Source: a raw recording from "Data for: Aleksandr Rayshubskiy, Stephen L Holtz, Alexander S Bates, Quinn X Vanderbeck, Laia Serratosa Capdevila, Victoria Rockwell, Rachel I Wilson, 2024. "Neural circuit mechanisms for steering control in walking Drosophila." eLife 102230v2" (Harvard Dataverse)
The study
The paper concerns neural circuits for steering in walking Drosophila. This part of the deposit holds 177 two-photon trials of the central complex, from four experimental and four control flies. File labels suggest that puffs (presumably ATP) were meant to activate P-EN1 neurons through the channel P2X2 while E-PG compass neurons were imaged; controls lack the P-EN1 driver. All of this is inferred.

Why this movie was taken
It is one trial of that collection, experimental fly 22, trial 12, not chosen for what it shows. The fly is inferred to be tethered on a ball; walking is not shown. Top: green, inferred GCaMP6f in E-PG neurons (brighter when calcium rises); magenta, red detector, source unknown. Bottom: green dF/F of the same field, black-red-yellow-white for 0 to 1.5, relative to each pixel's 20th percentile. 250 frames, 0.2421 s each, 0 to 60.5 s. Inferred puffs at 6.2, 20.3, 28.2, 37.7, 47.6 and 54.9 s; substance, dose and site not recorded. Each frame averages 3 volumes of 16 planes, so depths overlap; smoothed, no motion correction, so brain movement can alter dF/F. Neuropil not named; orientation and scale unknown.

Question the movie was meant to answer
Where and when does the green signal change during the trial, and do any changes bear a relation to the inferred puff times?

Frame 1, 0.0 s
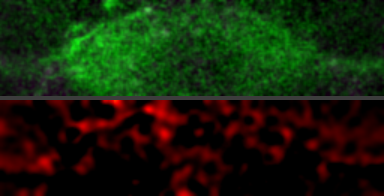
E-PG neurons are the fly's compass cells. In other work, each one samples a wedge of the ring-shaped ellipsoid body and projects to the protocerebral bridge and gall. Recurrent excitation and broad inhibition confine their activity to one "bump" that tracks heading. P-EN1 neurons receive E-PG input in the bridge and return it to the ellipsoid body shifted by one step, so that turning, which makes one side's P-ENs more active, pushes the bump round. The experiment presumably opens P2X2, an ATP-gated cation channel, in P-EN1 cells, to ask whether forcing them to fire adds to or relocates E-PG activity. Puffs may also act mechanically, which is why driverless controls matter.

Here, before the first inferred puff at 6.2 s, the E-PG arbor shows no clear bump. GCaMP fills a broad, arched neuropil, probably the ellipsoid body seen obliquely, with a dimmer lower centre and brighter processes along one flank. That brightness may reflect dense arbor or more indicator rather than firing, since dF/F there is not selectively raised. The dF/F is low and patchy, extending into dim tissue outside the neuropil, where noise over a small baseline probably explains it. One frame cannot exclude weak, localized activity.

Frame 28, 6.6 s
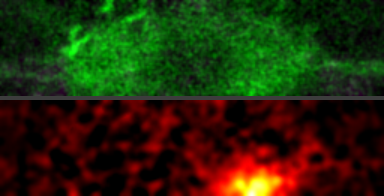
A compact group of E-PG processes has switched on strongly within about 0.4 s of the inferred puff. GCaMP brightens in the lower part of the arch, on the flank opposite the bright processes, and dF/F there approaches the top of its range, while the rest of the arbor stays near its earlier patchy level. The sector is still at baseline at 6.1 s, shows only a weak rise at 6.3 s and is near its peak by 6.6 s, so the activity follows the puff rather than leading it.

This fits P-EN1 cells, depolarized through P2X2, exciting the E-PG cells they contact in one sector, with E-PG recurrence perhaps amplifying it. A spontaneous bump or a mechanical effect remains possible from one event. Brain movement is unlikely: the thin processes hold still, unlike in the first 1.5 s, when the brain was displaced and dF/F traced their outlines. The active patch reaches the field edge, so its full extent is unknown.

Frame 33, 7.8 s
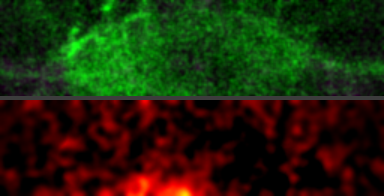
The E-PG activity leaves the sector that lit up near the puff and reappears farther round the arbor. The first group fades mostly in place from 6.8 to 7.5 s; then, within one 0.24 s step, its remnant vanishes and GCaMP rises in two adjoining patches, from the lower centre into the flank with the bright processes. The vacated sector drops to very low dF/F, and its raw GCaMP falls below the quiet level it held before the puff.

Gain in one place with loss in another fits a compass bump whose neighbours excite one another while broad inhibition silences the rest; a fall below the resting level suggests active suppression rather than a mere return to quiet. The abrupt change looks more like a jump than a smooth sweep, but part of the path may lie beyond the field edge. P-EN1 drive could have forced the first position and the network then reset, or the fly could have turned; with walking unseen, neither is established. The thin processes barely move across the switch, so brain movement is an unlikely cause.

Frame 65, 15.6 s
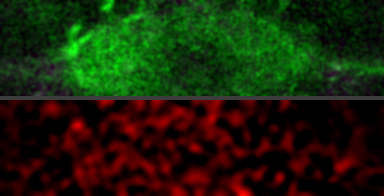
The E-PG bump slides deeper into the flank with the bright processes, fades, and then activity hops back to the opposite flank with no puff to drive it. The lower centre weakens after 8.5 s while that flank stays active until about 9.9 s, then dims from 10.4 s and is faint by 11.7 s. The brain shifts briefly between 9.4 and 10.2 s, but the flank is active before the shift and still weakly active after it. The opposite flank stays at very low dF/F until about 11.4 s, as broad inhibition would predict. After a weak signal at the lower centre at 12.4 s, cells low on that opposite flank switch on within one step at 12.6 s, more weakly than at 6.6 s, and quiet by 14.3 s. No clear bump remains at 15.6 s.

The 12.6 s event comes 6.4 s after the puff and before the next, in roughly the sector active at 6.6 s. That sector can therefore activate abruptly without a nearby puff, which weakens the case that the puff caused the first response. The bump probably moves with unseen turning or intrinsic drift. Its absence now could mean low amplitude or a position beyond the field edge.

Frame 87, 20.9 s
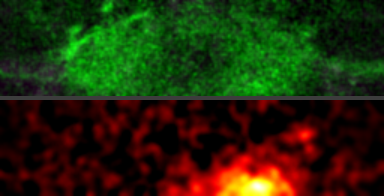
Around the second inferred puff (20.3 s), the E-PG bump again relocates to the sector that lit up after the first. No clear bump is present until about 17.5 s. From 17.7 s, cells from the lower centre toward the flank with the bright processes activate without a nearby puff and stay active through 20.4 s, while the opposite flank sits at very low dF/F, its raw GCaMP about a fifth below its quiet level. Between 20.4 and 20.7 s this reverses: the first group goes quiet and GCaMP rises low on the opposite flank, reaching dF/F near the top of its range at 20.9 s. A small spot on that flank's outer margin brightens with it.

The switch thus follows the puff by about 0.1 to 0.4 s. Because an established bump was abolished as the new one appeared, the puff probably did more than amplify existing activity. P-EN1 drive could excite one sector until broad inhibition silences its rival. Two strong responses in one place strengthen the puff link that the weaker 12.6 s event had weakened. An unseen turn or a mechanical effect remains possible.

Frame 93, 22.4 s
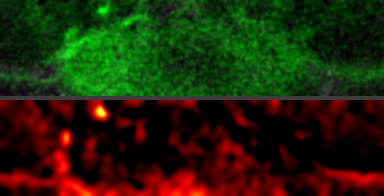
The puff-associated E-PG bump is short-lived: its cells quiet within about 0.7 s, and no comparably strong bump replaces it. GCaMP signal stays high at 21.1 s, drops steeply by 21.4 s and is weak by 21.6 s, while its remnant extends toward the lower centre and lingers there faintly until 22.1 s. So fast a fall approaches the decay of GCaMP6f itself, so firing probably stopped abruptly, as expected if P-EN1 drive ended as ATP cleared or P2X2 desensitized. A bump sliding beyond the field edge would look similar.

After the first puff, activity reappeared elsewhere within about 1.6 s of the puff; here, about 2.1 s after it, none clearly has. A brief forced response may therefore be the more repeatable part, with the later position depending on network state or turning.

At 22.4 s the brain shifts: the thin processes are displaced and dF/F traces their edges and the lateral tracts, so the raised signal at the lower centre cannot be read confidently as new firing.

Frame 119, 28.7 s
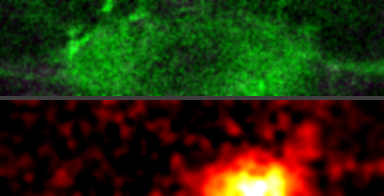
The third inferred puff (28.2 s) is again accompanied by strong E-PG activity in the sector that lit up around the first two. E-PG cells show no clear bump from 23.3 to 25.5 s. A weak rise begins at the lower centre by 26.5 s and extends toward the flank with the bright processes by 27.7 s, while the opposite flank falls to very low dF/F. By 28.7 s the weak bump has gone and GCaMP is bright low on that opposite flank, with dF/F at the top of its range.

Three responses at one place, from different starting states, favour a fixed input over a chance turn: probably P-EN1 cells at one puff site exciting the same E-PG wedges, with inhibition suppressing the rival bump. A mechanical effect still needs the driverless controls. Slight shifts of the thin processes cannot easily explain so broad a rise. The edge and lower-centre signals at 22.4 s had largely vanished by 23.3 s, supporting brain movement there.

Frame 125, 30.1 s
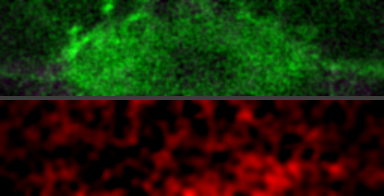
The puff-associated E-PG bump ends in two steps this time. GCaMP stays near maximal at 28.9 s, then falls steeply by 29.4 s, as the second response did, consistent with P-EN1 drive stopping. But the cells do not go quiet at once: at 29.6 and 29.9 s a weaker, broader activity occupies the same sector and reaches farther up that flank, before dropping to a faint residue at 30.1 s. Recurrent E-PG excitation may have briefly held a weak bump near the forced position, perhaps nudged round by P-EN input; residual ATP or a small turn could do the same.

The narrow streak along the flank's outer margin at 28.9 s, reduced to a spot by 29.2 s, lies where a spot also brightened with the second response. The thin processes do not move here, so an active neurite is more likely than a brain shift.

The opposite flank never takes over, so through about 1.9 s after the puff, the jump seen after the first puff has not recurred.

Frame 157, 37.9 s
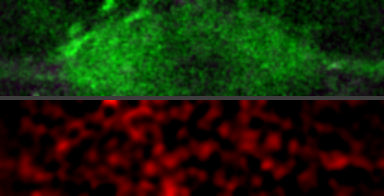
The E-PG bump now moves by itself, passing between neighbouring groups twice with no puff nearby. As the puff sector quiets after 30.1 s, weak activity appears at the lower centre at 30.6 s and reaches toward the flank with the bright processes by 31.1 s. By 31.6 s it is back in the puff sector, about 3.4 s after the last puff, and stays there at moderate dF/F, strongest at 34.5 s. Between 34.7 and 35.0 s it moves to the lower centre, then slightly into the flank with the bright processes by 36.0 s, while the vacated flank falls to low dF/F.

This passage between adjacent groups fits recurrent excitation carrying one bump, probably shifted by P-EN input during an unseen turn or by intrinsic drift. Each passage takes about half a second or less, so abruptness alone does not mark a puff-forced relocation. As at 12.6 s, the puff sector activates without a nearby puff, but more weakly.

The bump has largely faded by 37.2 s, before the fourth inferred puff. At 37.9 s, 0.2 s after that puff, only a lower-centre residue remains and the usual sector has not responded, which may simply be too early.

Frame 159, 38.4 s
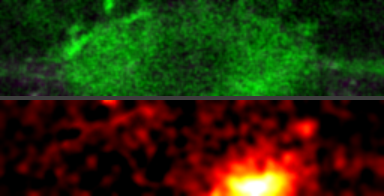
The E-PG cells in the usual puff sector have now responded to the fourth inferred puff, so their silence at 37.9 s was simply too early. GCaMP rises there by 38.1 s, first with two hot spots, and by 38.4 s these have merged into one broader patch at the top of the dF/F range. Onset therefore falls about 0.2 to 0.4 s after the inferred puff, much as after the second. That delay is plausible for ATP reaching P-EN1 cells, P2X2 depolarizing them and E-PG calcium building up, although a mechanical effect could be as quick.

The lower-centre residue is gone by 38.1 s. Because that bump had faded before the puff, this response says less about forced suppression than the second did. Four strong responses in one place make coincidental turns less likely.

A small spot on the flank's outer margin brightens in raw GCaMP too, as it did with the second and third responses; an active neurite is possible, but slight movement is not excluded.

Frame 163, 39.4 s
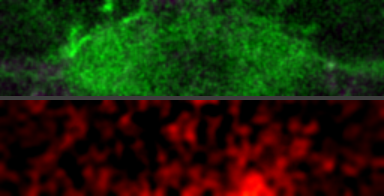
The forced E-PG activity weakens in its own sector, without handing over to another group or going fully silent. GCaMP stays near maximal and spreads slightly wider at 38.6 s, then dF/F falls stepwise through 38.9 and 39.1 s to roughly a quarter of its peak by 39.4 s, strongest at the field edge. This decline, over about 0.7 s, is compatible with P-EN1 drive ending as ATP clears or P2X2 desensitizes, blurred by GCaMP6f's own decay. What remains is still above the level before the puff, so some cells probably keep firing, perhaps held by recurrent excitation. A slide of part of the bump beyond the field edge cannot be excluded.

The opposite flank is low at 39.1 s and only patchy at 39.4 s, perhaps because inhibition is easing, but it holds no bump about 1.7 s after the puff.

The outer-margin spot persists through 38.9 s and fades along with the bump. That shared time course modestly favours an active neurite over a brief movement.

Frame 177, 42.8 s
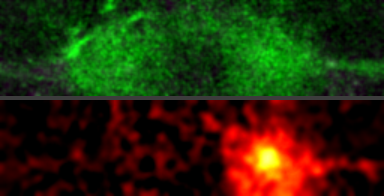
The E-PG bump strengthens again in the puff sector and then shifts farther up that flank, with no puff nearby. Activity left from the fourth response never quite disappears; it grows slowly from 39.6 s. Near the field edge it is strong at 40.6 s, weaker by 41.5 s, centred higher by 42.3 s, and intense mid-flank at 42.8 s, about 5 s after the fourth puff. The flank with the bright processes stays low, as expected if broad inhibition lets one bump prevail.

The regrowth could be recurrent E-PG excitation rebuilding a bump where P-EN1 drive left it, and the later shift could be unseen turning or drift. Lingering ATP seems less likely to explain strengthening so late. Since near-maximal dF/F arises here without a puff, amplitude alone cannot identify a forced response; timing and position are better guides.

The lateral tract beside the active flank also brightens, perhaps from active E-PG neurites, though a small brain shift could contribute.

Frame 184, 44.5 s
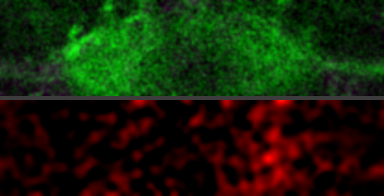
The E-PG bump peaks without a nearby puff and then collapses where it stands. GCaMP rises across a widening mid-flank group until 43.2 s, about 5.5 s after the fourth puff, when dF/F reaches the top of its range over a large patch. The patch dims through 43.7 and 44.0 s and is only a faint residue by 44.5 s. Its centre stays well inside the field, so this looks like loss of firing rather than a slide out of view. Recurrent excitation, perhaps boosted by an unseen turn, may have built the peak before input dropped or inhibition prevailed.

The opposite flank holds no clear bump, so activity was not visibly handed over. Because this apparently unforced bump also fades within about 1.3 s, the fast declines I linked to ATP clearance or P2X2 desensitization are not specific to the end of P-EN1 drive.

The lateral tract's dF/F weakens as the bump does, modestly favouring active neurites.

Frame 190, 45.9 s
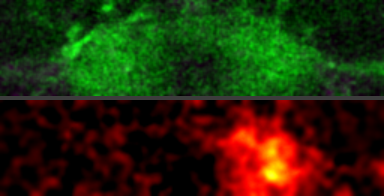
The E-PG bump rebuilds on the flank excited by the puffs, starting at the field edge and climbing to mid-flank, with no puff nearby. A weak rise appears low in that sector at 44.7 to 44.9 s, wavers at 45.2 s, then strengthens quickly from 45.4 s. By 45.9 s raw GCaMP is brighter across the mid-flank and dF/F is high, though below the 43.2 s peak. The opposite flank stays low, consistent with broad inhibition.

This is 8.2 s after the fourth puff and repeats the edge-to-mid-flank shift of 40.6 to 42.8 s. Recurrent excitation probably regrows the bump, while P-EN input from unseen turning, or drift, could move it. The early edge signal means the 44.5 s fading need not have been pure loss of firing: some activity may have passed to cells beyond the field.

Because this flank has now held most of the activity since the fourth puff, a further response there at 47.6 s would be weaker evidence of forcing.

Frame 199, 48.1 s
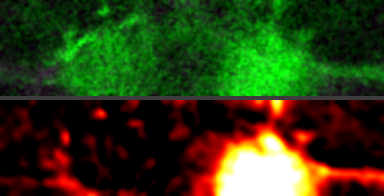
The E-PG bump surges in two stages around the fifth inferred puff (47.6 s), and the first stage starts too early to be credited to it. Mid-flank activity sags until 47.1 s, rises by 47.4 s and reaches the top of the dF/F range by 47.6 s. Recurrent excitation or an unseen turn probably produced this regrowth, as at 43.2 s, unless the inferred puff time is slightly late.

By 47.9 s, about 0.3 s after the puff, GCaMP brightens strongly lower down, and by 48.1 s the active group fills the usual puff sector to the field edge. That timing matches the earlier responses and, with the place, fits P-EN1 drive recruiting E-PG cells beside a bump already there. Continued spontaneous growth or drift could look similar, so this is weaker evidence than the second and third responses.

The lateral tract and a process above the flank also brighten, perhaps as active neurites. The brain makes one of its largest shifts of the trial at 48.1 s, which explains the dF/F outlines beside the opposite flank, but the main rise precedes that shift.

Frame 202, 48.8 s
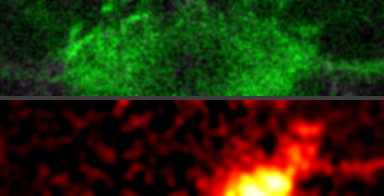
The E-PG bump contracts into the usual puff sector, its mid-flank part fading first. GCaMP dims from mid-flank downward at 48.4 and 48.6 s, leaving high dF/F near the field edge; the loss then slows, and a smaller core persists at 48.8 s, 1.2 s after the fifth puff. The puff sector thus joined the existing bump, then outlasted it, so the net result is a short shift toward that sector. P-EN1 drive could have pulled the bump there while inhibition quieted the mid-flank cells, but a small turn or natural decay could do the same. The opposite flank again takes over nothing.

The outer-margin spot brightens through 48.6 s as the mid-flank fades, and weaker activity links it to the core. Its return after a fourth puff favours an active neurite, although the thin processes shift slightly. The edge signals beside the opposite flank vanish by 48.4 s, supporting brief movement there.

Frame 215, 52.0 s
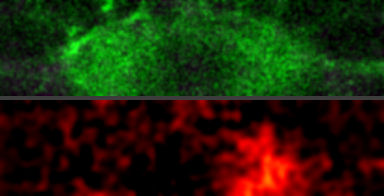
The E-PG network now holds a weak, nearly stationary bump in the usual puff sector instead of shutting down. dF/F drops steeply from its near-maximal core between 48.8 and 49.3 s. After that, broader, moderate activity from the field edge toward mid-flank persists, weakening only slowly through 52.0 s, 4.4 s after the fifth puff. GCaMP6f decay is too fast to explain this, so some cells are probably still firing.

The fast loss may be P-EN1 drive ending, and the plateau recurrent E-PG excitation holding a bump at one heading, perhaps in a fly that is barely turning. It resembles the brief weak activity after the third puff but lasts far longer. Because a bump was here before this puff, the plateau may simply be that bump continuing; lingering ATP is also possible. The lower centre and opposite flank stay low, consistent with broad inhibition.

The outer-margin spot fades with the fast phase, again tracking strong activity.

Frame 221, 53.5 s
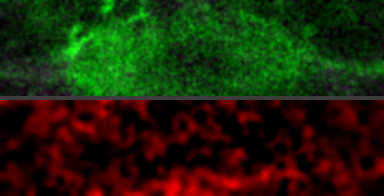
The E-PG bump flares once more in the puff sector without a nearby puff, then leaves it for the lower centre. The weak plateau contracts toward the field edge by 52.2 s, and GCaMP then rises there to high dF/F at 52.7 s, 5.1 s after the fifth puff. Recurrent excitation or an unseen turn could produce this regrowth; a late strengthening makes lingering ATP less likely as the plateau's cause.

By 53.0 s the sector has lost most of its signal, and a weak band stretches along the field edge to the lower centre, where the residue is concentrated by 53.5 s. This recalls the quick passage from the same sector to the lower centre between 34.7 and 35.0 s; much of the bump may lie beyond the field. The brain shifts slightly at 52.7 s, which could have exaggerated the peak and its sudden loss.

With the puff sector nearly quiet before the sixth inferred puff (54.9 s), a response there would be easier to interpret than at the fifth.

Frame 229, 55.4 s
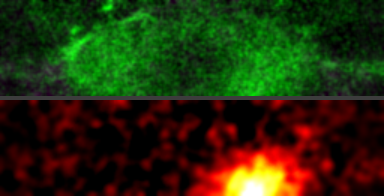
The E-PG cells in the usual puff sector answer the sixth inferred puff (54.9 s) from a nearly silent start. They are still at patchy baseline at 55.2 s, but by 55.4 s raw GCaMP brightens low on that flank and dF/F reaches the top of its range at the field edge. Onset is thus about 0.3 to 0.5 s after the puff, overlapping the fourth response's 0.2 to 0.4 s. A similar delay is expected if ATP opens P2X2 and P-EN1 cells then drive these E-PG cells. With no bump already in the sector, this is stronger evidence of forcing than the fifth response.

Before this, a weak bump lingers at the lower centre, partly at the field edge, from 53.7 to 54.7 s, and is gone by 55.2 s. Its loss precedes visible excitation, so it may have faded or moved out of view spontaneously; early inhibition is possible but unproven. Because this sector also flares without puffs, and a mechanical effect could share the timing, driverless controls remain decisive.

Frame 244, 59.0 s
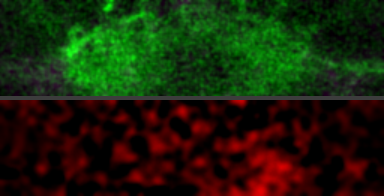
The E-PG response to the sixth puff follows a two-part course: a brief strong phase, then a moderate plateau in the same sector that spreads up the flank. GCaMP stays bright and dF/F near maximal at the field edge through 55.9 s, then falls sharply by 56.4 s, as P-EN1 drive probably ends. The edge cells do not fall silent but hold moderate dF/F. From 57.8 s, 2.9 s after the puff, the active group broadens toward mid-flank; it holds through 58.6 s and is weak by 59.0 s.

This resembles the persistence after the fifth puff, though shorter. Recurrent excitation may hold a bump near the forced position and let it creep round, or activity may have returned from beyond the field; an unseen turn could do either. The opposite flank again takes over nothing, so the strong jump after the first puff looks exceptional, with only a weak counterpart at 30.6 to 31.1 s after the third.

The outer-margin spot flares at 55.9 s and fades with the strong phase, for a fifth puff, further favouring an active neurite. Strong activity accompanied all six puffs in one sector, but what follows varies.

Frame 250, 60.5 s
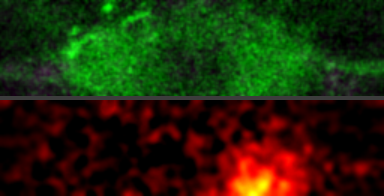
The E-PG bump regrows once more in the puff sector, with no puff nearby, and the trial ends while it is still active. dF/F rises at the field edge by 59.5 s, 4.6 s after the sixth puff, dips at 60.0 s, then becomes high and broader at 60.3 and 60.5 s, short of the puff-associated peaks. Raw GCaMP brightens there too, and the thin processes hold still. The opposite flank stays low, as broad inhibition would predict.

Early in the trial the bump also visited the lower centre and opposite flank; since the fourth puff it has left this flank only briefly, around 53 to 55 s. Recurrent excitation may keep rebuilding a bump where P-EN1 drive left it, or the fly may simply keep headings represented here.

Across the trial, early strong activity in one sector accompanies all six puffs, most convincingly the second, third, fourth and sixth. In one trial from a driverless control fly, puffs brought no such rise although its E-PG bump came and went. That favours P-EN1 drive, but one control and unseen walking do not prove it.

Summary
E-PG compass neurons excite their neighbours and recruit broad inhibition, so in other work one bump of activity survives and tracks heading; P-EN neurons excite E-PG cells [PMC5440168, PMC6150698] and shift the bump round the ring. Here GCaMP shows no clear bump at first. E-PG cells low on one flank then become strongly active within about 0.5 s of all six inferred puffs (seen at 6.6, 20.9, 28.7, 38.1–38.4, 47.9–48.1 and 55.4 s), as expected if P-EN1 cells, depolarized through P2X2, excite the same wedges. At the second and third puffs, activity elsewhere disappears as this sector switches on. The strong phase fades within about 1–2 s, and its sequel varies: a jump to the opposite flank (7.8 s), quiet (by 23.3 s), a brief weaker plateau then a weak visit to the lower centre (29.6–31.1 s), or activity persisting in the sector (39.4–42.8, 49.3–52.0 and 56.4–58.6 s). Between puffs the bump also forms, hops between neighbouring groups (12.6 and 34.7–35.0 s), peaks (43.2 s) and collapses, probably through recurrence, unseen turning or drift.

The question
The movie answers this in large part. It shows where and when: E-PG calcium rises mainly in one sector, and at times at the lower centre and on the opposite flank. The rises in that sector are locked to the puffs far better than the same puff pattern placed at random times (about 1 in 700 shifts does as well). The second (silent at 20.4 s, active by 20.7 s), fourth (silent at 37.9 s, active by 38.1 s) and sixth (baseline at 55.2 s, active at 55.4 s) give the clearest timing; the second and third show relocation. The fifth is ambiguous because its rise begins by 47.4 s. Trials from two other experimental flies also show puff-locked rises, whereas one trial from a driverless control fly shows none, although its bump flares between puffs. This favours P-EN1 drive over a mechanical effect, but it is a single control, dose and site are unrecorded, and walking is unseen. Unforced activity in the same sector (12.6, 32.8, 43.2, 60.5 s) and brief brain shifts (9.4–10.2, 22.4, 48.1 s) limit what any one event can show.

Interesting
1. After the fourth puff, E-PG activity stayed in the puff sector and the flank above it almost continuously (38–53 s, then again from 55.4 s), whereas earlier the bump often sat at the lower centre or on the opposite flank. Recurrence or short-term plasticity may leave a trace of the forced position, or the fly may favour that heading. Low confidence. Compare occupancy before and after puffs with sham puffs, with walking recorded, and move the puff site.

2. At the second and third puffs, a bump elsewhere vanished as the forced one appeared, suggesting winner-take-all competition. When the bump sat elsewhere, raw GCaMP in the puff sector fell about 14–18% below its quiet level, as active inhibition would predict. Moderate confidence in the switch, low in its mechanism. Image the whole ring faster, and silence the inhibitory ring neurons or Δ7 cells, whose activation inhibits E-PG cells in other work [PMC6150698]; if that inhibition drives the switch, both bumps should then coexist.

3. A small spot on the outer margin of the puff-sector flank brightened with five of the six puff responses (20.9, 28.9–29.2, 38.4, 48.6 and 55.9 s) and faded with the strong phase, but hardly responded to the unforced mid-flank peak at 43.2 s. It may be an E-PG neurite belonging to the forced sector. Moderate confidence that it is active, since the brain was nearly still at most of these times. Test with single-cell labelling and motion-corrected imaging with a calcium-insensitive marker.

